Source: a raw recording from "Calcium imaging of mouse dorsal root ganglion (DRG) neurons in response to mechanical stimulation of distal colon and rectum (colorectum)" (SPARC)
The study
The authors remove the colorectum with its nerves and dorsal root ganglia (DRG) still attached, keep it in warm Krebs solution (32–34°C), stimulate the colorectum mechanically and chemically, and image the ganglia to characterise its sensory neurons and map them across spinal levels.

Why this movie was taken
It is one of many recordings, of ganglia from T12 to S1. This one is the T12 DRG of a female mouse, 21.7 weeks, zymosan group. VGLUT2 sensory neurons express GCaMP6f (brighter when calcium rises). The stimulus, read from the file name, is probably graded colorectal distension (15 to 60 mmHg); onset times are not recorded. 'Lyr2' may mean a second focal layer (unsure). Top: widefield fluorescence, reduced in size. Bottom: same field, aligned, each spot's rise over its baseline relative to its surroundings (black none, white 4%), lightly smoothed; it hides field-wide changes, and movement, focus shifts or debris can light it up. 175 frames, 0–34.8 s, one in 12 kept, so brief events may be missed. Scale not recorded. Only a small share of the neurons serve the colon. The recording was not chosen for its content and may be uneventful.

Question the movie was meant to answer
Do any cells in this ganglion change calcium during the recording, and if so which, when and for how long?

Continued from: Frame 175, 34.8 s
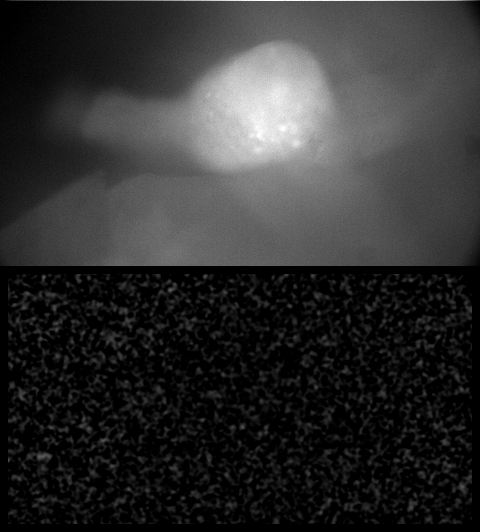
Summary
T12 sensory neurons carry spikes from peripheral endings toward the spinal cord. When spikes invade the soma, voltage-gated channels admit calcium and GCaMP6f brightens; pumps and mitochondria then clear the load. Most of the ganglion stayed at its relative baseline, but three somata changed. One neuron in the bright marginal cluster was already raised at 0.0 s, was highest from 1.0 to 1.8 s (4–5% above its surroundings) and was nearly clear by 4.4 s. A neuron in the ganglion body responded from 4.2 to about 9.2 s, then again from 9.8 s, with a plateau from 10.8 to 12.6 s, a slow decline and a steeper fall after about 19.2 s, almost clear by 21.6 s. Both signals occupy the same place, so one neuron fired twice. A soma at the cluster's inner edge rose slowly from about 11.8 s, peaked near 3% at 14.0 s and faded by 15.0 s, then responded again, abruptly, from 22.0 to 23.4 s. Afterwards the somata were quiet, except for a faint signal in the inner-edge soma from 34.0 s to the end.

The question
Yes, three cells change calcium: the cluster neuron for at least 4 s (onset missed; 0.0 s shows it raised), the body neuron for about 5 s and then about 12 s (7.4 and 12.6 s show it active, 23.8 s almost silent), and the weaker inner-edge soma for about 3 s and then 1.5 s (13.8 and 22.8 s). A third inner-edge response at 34 s is only possible. The ganglion moved too little to produce these signals. Brief spikes and ganglion-wide changes could be missed. The movie cannot say whether distension caused the responses, or whether these cells supply the colorectum: no stimulus trace or unstimulated recording is available. In a mucosal-shear recording of the same layer, the cluster neuron and the inner-edge soma are active again while the body neuron is silent, so the first two either answer both stimuli or fire on their own.

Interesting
1. The body neuron's second response rose faster (about 1 s against over 2 s), was slightly larger and lasted over twice as long. The two onsets are 5.6 s apart, close to the 5 s pressure steps used in a similar colorectum–DRG preparation (PMC6513768), and the cell is silent during shear. A stronger step recruiting a stretch-sensitive afferent would fit, as would an ending sensitised by the first response, but one interval can match by chance. Full-rate imaging aligned to a pressure trace, with repeated equal steps, would separate them.

2. The same soma cleared its first load with a time constant of about 1.4 s. Its second declined for about 8 s with a constant near 10 s, then fell with one of about 2 s. Tapering firing that then stopped is the simplest reading; mitochondria releasing stored calcium until empty could look similar. Confidence is moderate. Recording spikes while imaging, or blocking mitochondrial calcium exchange, would test it.

3. Neighbours of each active soma showed no matching rise, so cells probably acted independently. In other work, chemically induced colitis in mice increases gap-junction coupling between satellite glia and, in a minority, between DRG neurons (PMC4602093); this zymosan-group ganglion shows no obvious coupling, but one recording is weak evidence. Comparing paired activity between zymosan and control ganglia, with and without gap-junction blockers, would test it.

